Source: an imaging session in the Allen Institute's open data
# What inhibitory neurons do while a picture stands still

A mouse that is still learning its task licks too early, and in this task every early lick postpones the next event. This mouse thereby kept one motionless pattern of stripes on the screen for as long as 76 seconds. Her impatience shows what the inhibitory neurons of primary visual cortex (V1) do long after a picture has stopped being new.

Their response to its arrival was over in about a second and a half. Yet more than half of the cells then held a level of activity that depended on which picture was present, down to where its light and dark bars lay, and this pattern was still intact half a minute later. Meanwhile a tightly coupled group near the cortical surface tended to grow more active the longer nothing changed, whichever picture it was. The same small patch of inhibitory circuitry thus reflected three things: that something had changed, what was there now and, loosely, how long the mouse had been waiting.

## The circuit and the experiment

Cortical inhibitory neurons fall into several families, known from other work. Parvalbumin (PV) cells inhibit the cell bodies of excitatory neurons, and somatostatin (SST) cells inhibit their dendrites. VIP cells mainly inhibit other inhibitory cells, especially SST cells, which inhibit them in return. Layer 1 holds further types that regulate input arriving from distant areas. Here all the families carried the calcium indicator jGCaMP8s, so no cell's family is known, and every assignment below is a guess.

The session lasted an hour, in one female mouse about four months old. Eight planes, from 36 µm (taken as layer 1) to 296 µm deep, covered a 400 µm square of V1 about 9.5 times a second. They held 469 cell bodies, counting once any cell seen in two planes and leaving out those at the drifting image border. Activity is given as ΔF/F, the percentage by which fluorescence exceeds a cell's baseline. Differences are in percentage points.

This was the first stage of change-detection training in which water must be earned (Groblewski et al., 2020). A static grating stays on the screen until it switches between vertical and horizontal, and a lick within a second brings water. Each orientation came in two versions, half a turn apart, which in this protocol swaps the light and dark bars. There were 229 changes, a median of 11.6 s apart.

The mouse aborted 73% of trials by licking early. In the first 45 minutes she caught 91 of 138 changes (66%), where her habitual licking predicts about 35%. But she licked almost as often on sham trials with no change (9 of 15), so her skill was modest at best. In the last quarter of an hour she caught only 7 of 78. She shuffled on her running disc but never ran, so nothing that follows is an effect of running.

## A change excites most cells, whether or not the mouse answers

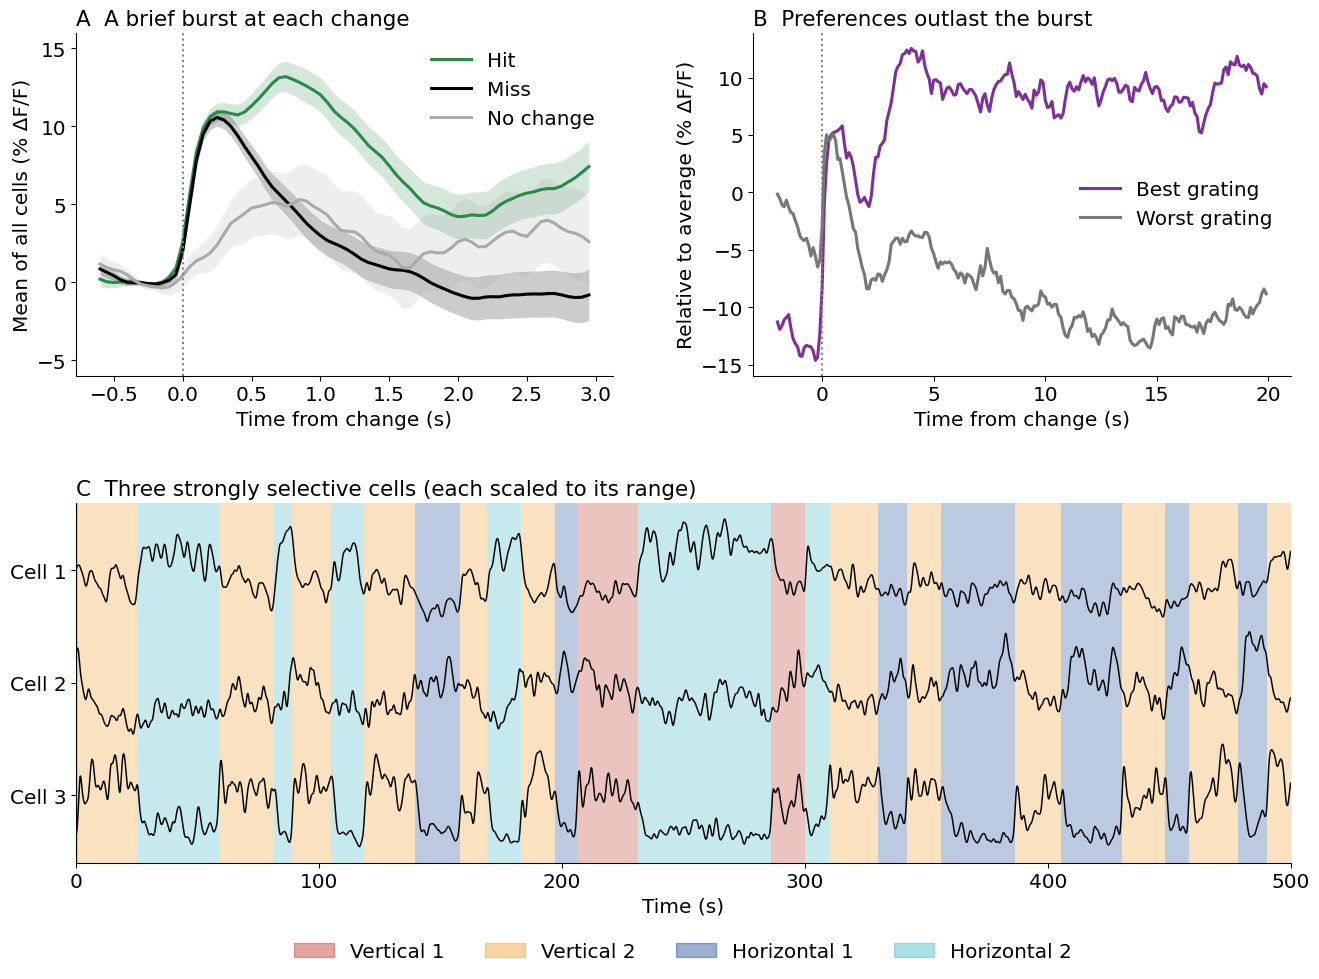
A change raised activity in 403 of the 469 cells (86%) and lowered it in 9 (panel A). The average rise in the first 0.4 s was 10 points, against under 3 at sham changes. When no lick followed, the burst peaked at about 0.25 s, had halved by 0.8 s and was gone by 1.5 s. It was largest at 250–296 µm (14 points), smallest at 84–120 µm (6 points) and larger again in layer 1 (9 points). The surrounding mesh of inhibitory fibres, the neuropil, lit up too, but 66% of cells still rose when its signal was removed in full.

The burst said little about what the mouse would do. It measured 10.3 points on hits and 9.7 on misses (10.5 and 8.7 in the first 45 minutes, not a reliable difference). It was undiminished in the last quarter of an hour, when she had nearly stopped working. Hits and misses parted clearly only at about the time she began to lick. The changes she missed had therefore still reached V1.

The likely mechanism is pooling. PV cells in particular are known to collect input from many nearby excitatory cells, so almost any new image will drive them.

## The picture stays written in the cells for tens of seconds

Between 3.5 and 6.5 s after a change, with the burst long over, 292 cells (62%) held different levels of activity for the four gratings. Shuffling the gratings typically gave none. The share was 79% in the deepest planes and a little over half above them. Neither removing the neuropil signal nor allowing for licking, movement and reward made much difference.

These preferences did not fade (panels B and C above). In the 48 presentations lasting over 20 s, selective cells were 16 points more active for their best grating than for their worst at around 5 s, and 20 points more active at 16–20 s. Best and worst were defined on other presentations. The population pattern identified the grating in 95% of held-out presentations at 5 s, where chance is about 25%. It did so at 18–20 s in 47 of the 48 long presentations, and at 28–30 s in all 22 that lasted that long. Fifty-five cells from layer 1 were enough for 80% accuracy.

Slow decay of the calcium signal cannot explain a difference that holds for so long and then switches with the next grating. The cells must receive continuing, picture-specific input. Small eye movements might supply it by refreshing the retinal image, and eye position was not available. The evidence is mixed. After five seconds without a lick or a disc movement, accuracy fell from 98% to 90%. The difference between the two horizontal gratings shrank by about a fifth, and that between the two vertical ones by up to nearly half. Movement seems to strengthen the pattern, but most of it survives bodily stillness.

## The cells care where the bars fall

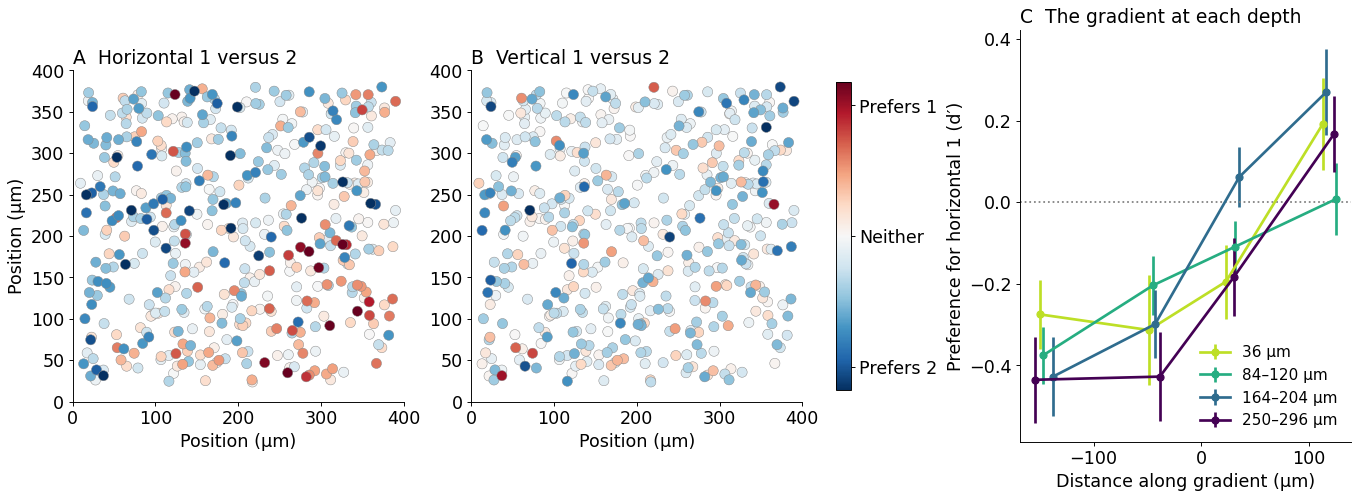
A cell whose inputs covered all bar positions evenly should barely notice when light and dark bars swap places. Yet 250 cells (53%) distinguished the two versions of at least one orientation, while 156 (33%) distinguished vertical from horizontal. On average, swapping the bars altered the population pattern about as much as turning the grating through 90°. The four pictures were not equally favoured. Of the 292 selective cells, 148 preferred the second horizontal grating and only 16 the first vertical one.

For the horizontal pair, preference formed a map (panel A). In the third of the field at one end, 75 cells preferred the second version and 6 the first. In the third at the other end the balance reversed, 18 to 40. The gradient ran in a similar direction from layer 1 to the deepest planes (panel C). A gradient fitted to the upper cells early in the session predicted the deeper cells' preferences later on (correlation 0.32, or 0.28 with the neuropil signal fully removed). The neuropil itself showed the same map more cleanly, with position explaining 68% of its variation, so even a signal pooled from many fibres can tell where the bars fall.

V1 is known to map the visual field across its surface, so the simplest reading is that this is the imprint of the stripes. One side of the patch looks at a different part of the bar pattern than the other, and inhibitory cells inherit that local bias throughout the depth sampled. Receptive fields were not measured, so this remains an inference.

For the cell bodies, the map is only part of the story. Position explained about 14% of the variation between cells, and neighbours often disagreed. Neither the vertical pair (panel B) nor orientation showed a reproducible gradient. Much of each preference probably comes from the cell's own choice of inputs, which would fit the finding that PV cells are wired most strongly to excitatory cells with similar responses (Znamenskiy et al., 2024).

## A stray lick moves the population as much as a new picture

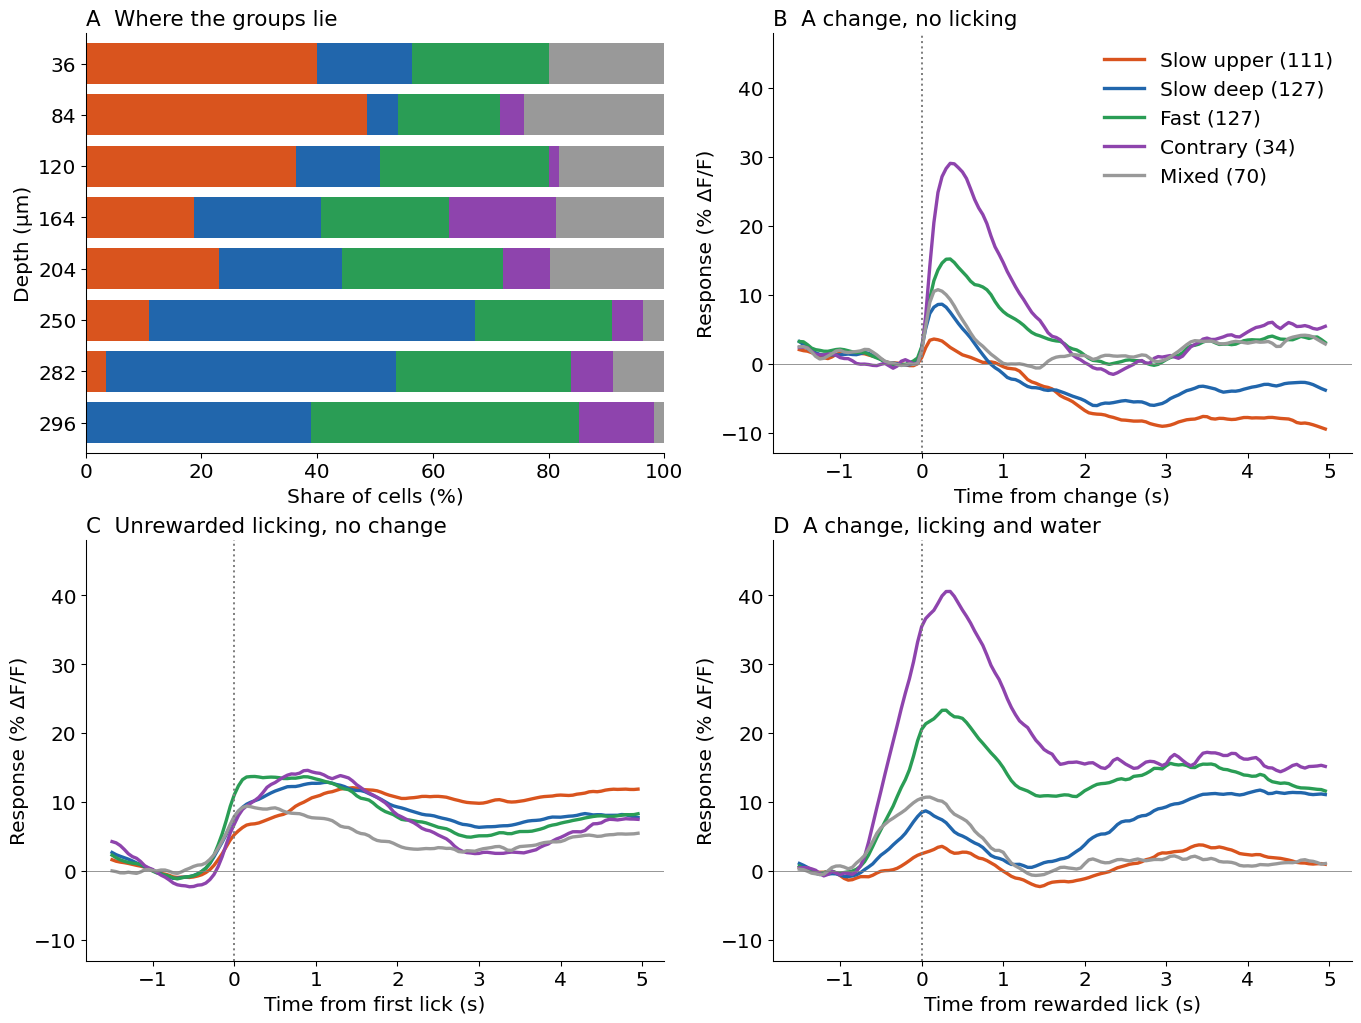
The mouse began 276 bouts of licking after a pause and well away from any change. These earned nothing, yet they raised activity in 441 cells (94%), by 11 points on average from the lull just before (panel C). The rise was half complete by the time the tongue reached the spout, in step with a small movement of the disc. With the neuropil signal fully removed, 363 cells still rose. Licking was not essential, for a dozen isolated disc movements without a lick also raised the population.

More generally, one shared fluctuation accounted for 32% of the variance in the cells' activity, and the population average followed the small movements of the disc with a correlation of 0.62. The likely source is a broadcast signal of movement or arousal, such as acetylcholine or feedback from motor areas. A shift of gaze accompanying each bout could contribute as well. In this early learner, the total amount of inhibitory activity was therefore a poor guide to whether anything had happened on the screen. The distinction lay in which cells responded.

## Slow cells and fast cells divide the work

Sorted by how they fluctuated together, the cells formed five groups. About 90% kept their group between interleaved halves of the session, and 75% between its first and second half-hours. The borders were soft, and the groups are best seen as regions of a continuum.

The 111 **slow upper** cells made up 42% of the population down to 120 µm and only 5% at 250 µm and below (panel A). Their fluctuations lasted about 9 s. They were the most tightly coupled group, with a mean pairwise correlation of 0.57, almost as high across 300 µm as between neighbours. A change barely excited them (3 points) and then pushed them below their starting level (panel B). Only 34% had a lasting preference that stood out from these shared swings, although together they still identified the grating 78% of the time.

The 127 **slow deep** cells made up nearly half of the deepest planes. Their fluctuations lasted about 6 s and partly followed the upper group's, but 76% of them were selective. The 127 **fast** cells occurred at every depth, fluctuated over less than 2 s and gave a 14-point burst at a change.

The 34 **contrary** cells, none of them in layer 1, were the most visual of all. Their burst averaged 26 points and 91% were selective. They were the only group that did not rise and fall with the slow upper cells (mean correlation −0.07). The remaining 70 cells had mixed properties.

Thirty cells (6%) showed neither a burst nor a lasting preference, and 21 of them belonged to the slow upper group. None was silent: all 30 followed licking or movement.

Other work has found that V1 inhibitory types lie along one molecular axis that predicts how arousal affects them. Most VIP cells and several layer 1 types sit at the arousal-driven end, and PV basket cells at the other (Bugeon et al., 2022). A reasonable guess is that the slow upper group is rich in VIP and layer 1 cells, while the fast and contrary groups contain PV and SST cells.

Most VIP cells are reported to be excited by reward (Szadai et al., 2022), but earned water brought no such rise in the slow upper cells (panel D). Between 1 and 2.5 s after a rewarded lick they were 1 point below their starting level, compared with 10 points above it after an unrewarded one. This is a weak test of the guess, because water always came with a change of picture, and a change alone lowered them by 8 points at that delay. Free drops, also given at a change, raised them by 20 points on the eight occasions that followed a run of misses, but by only 2 on the five that opened the session. Water may excite these cells mainly when it rouses the mouse.

## The upper cells climb while nothing changes

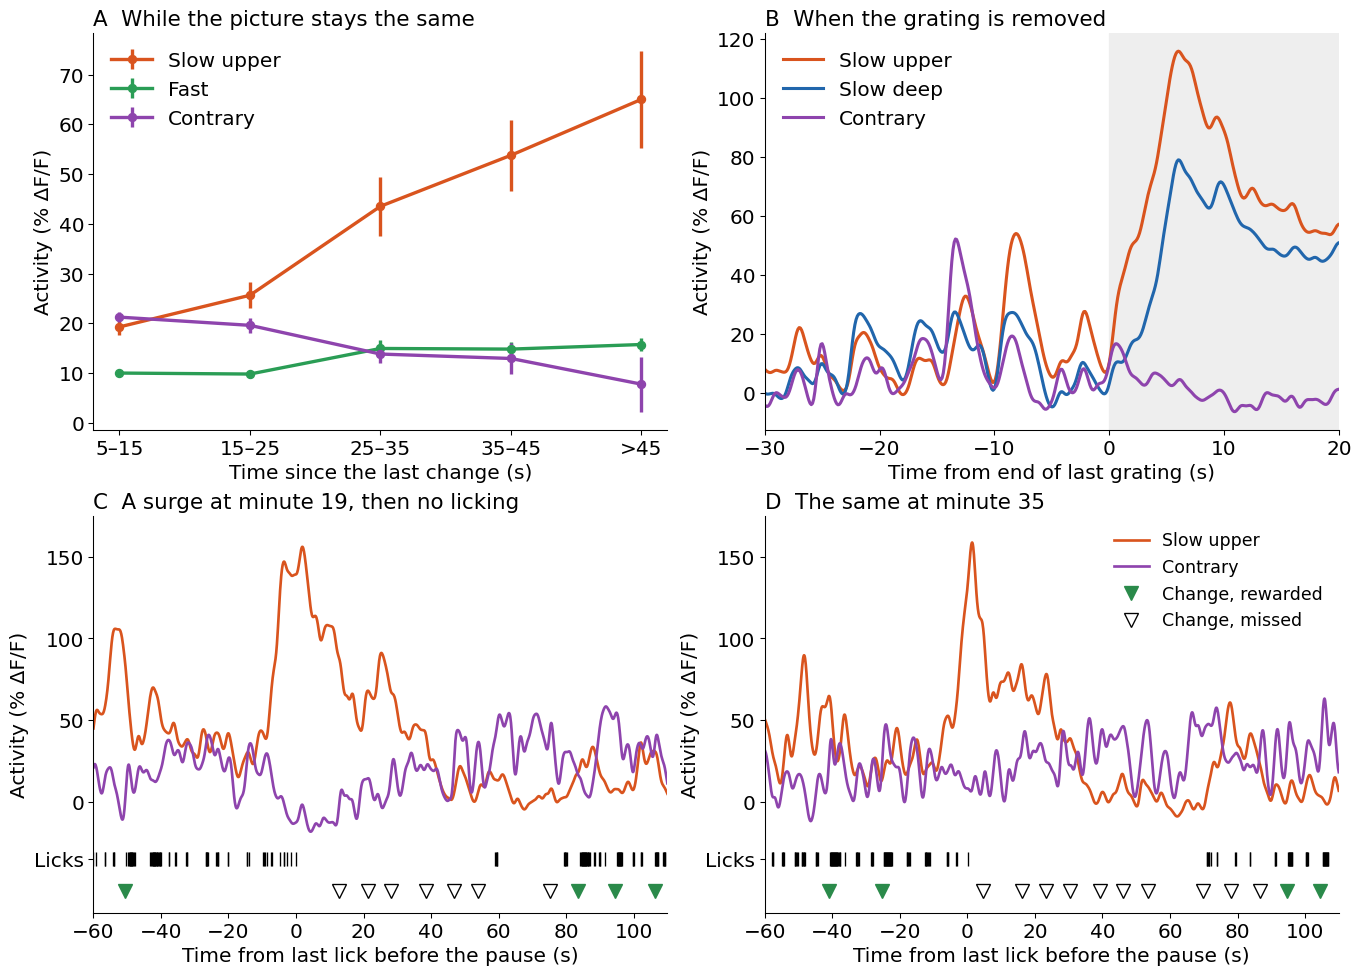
During the 45 minutes in which the mouse worked, the slow upper cells averaged 19% ΔF/F at 5–15 s after a change. They averaged 44% at 25–35 s, and 65% in the nine presentations that lasted beyond 45 s (panel A). Over the same span the contrary cells sank from 21% to 8%, and the fast cells rose only slightly.

Licking and disc movement stayed about level through these waits. With movement, licking, grating identity and time in the session allowed for, the upper cells' activity still correlated with the age of the picture at 0.46. The relation held both early and late in the working period. It makes a poor clock, however. Activity came in irregular swells, and it rose between about 10 and 25 s in only 17 of the 22 presentations that lasted over 30 s.

Every long wait was made by fruitless licking, and 27 of the 28 that exceeded 25 s began with water, so the climb could reflect mounting expectation or frustration. Missed changes help to separate the picture from the water, because they renew it without delivering anything. Time since the last water predicted the cells' activity poorly (0.13, not reliably above chance). And changes that drew no lick still lowered the cells by 9 points, compared with 3 points at change-free moments matched for prior activity. The margin is modest, though. Moments also matched for movement gave a 5-point fall, and 14 lick-free sham changes, starting from a higher level, gave 9.

The two ends of the session, when the screen was presumably blank, also point to the picture. When the last grating was removed, the slow upper cells rose by 64 points and the slow deep cells by 45, while the contrary cells did not rise (panel B). The mouse did not lick, and the upper cells had gained 37 points before she moved, whereas the deep cells rose mostly as she did so. Largely the same cells had been more active before the first grating appeared (correlation across cells 0.63). Each transition happened only once.

Together these observations suggest that a fresh, high-contrast picture holds the upper cells down. Its grip may weaken with age, although whether the cells would climb in a mouse that merely watched is unknown. VIP cells are known to favour low contrast and to be suppressed by strong gratings, the opposite of SST cells (Millman et al., 2020). Inhibitory circuits are also known to make some V1 cells weaken and others strengthen during prolonged stimulation (Heintz et al., 2022). A plausible mechanism is that visually driven inhibitory cells, perhaps the contrary group, slowly adapt and release the upper cells. That is a guess, since no connection was measured. It would also have to be a selective kind of adaptation, because the population as a whole went on identifying the grating.

## The two largest surges came as the mouse broke off

Twice, at minutes 19 and 35, the slow upper cells surged to about 150% ΔF/F, five times their session average (panels C and D). These were their two largest peaks of the task, and both came late in a long wait, 53 and 27 s after the last change. Each began several seconds before the mouse's last lick, and each was followed by a complete halt in licking, for 59 s and 71 s. No other pause in the first 45 minutes exceeded 25 s. She missed seven changes in a row after the first surge and ten after the second.

These lapses did not begin in drowsiness, for she was shifting about on the disc. Nor had V1 stopped responding: changes during the two pauses still evoked bursts of 12 and 8 points. A jolt of arousal, from a startle or discomfort, may have both driven the upper cells and interrupted the task. But two events cannot establish a cause, and a surge was no general signal to stop. The third largest, to 136% at minute 50, accompanied a spell of vigorous licking. Smaller surges, to around 100%, usually passed with licking intact, and across the session the upper cells' level before a change did not reliably predict a miss.

## What this session adds

Brief visual responses and strong modulation by movement are familiar properties of inhibitory neurons. What this one mouse adds is their behaviour over tens of seconds. Under a motionless image, inhibitory activity remained specific to that image and partly mapped across the cortex, while its balance shifted towards a superficial group that followed the animal's state. If those cells inhibit other inhibitory cells, their climb could make the cortex more responsive when a scene has gone stale. The inhibitory burst gave no clear verdict. It was slightly larger after waits of over 20 s (12 points against 9), but smaller when the upper cells were most active than when they were least (8 against 12). If they are layer 1 cells that inhibit dendrites, the climb could instead turn down input from distant areas. Knowing the cells' molecular identities would help to decide between the two.

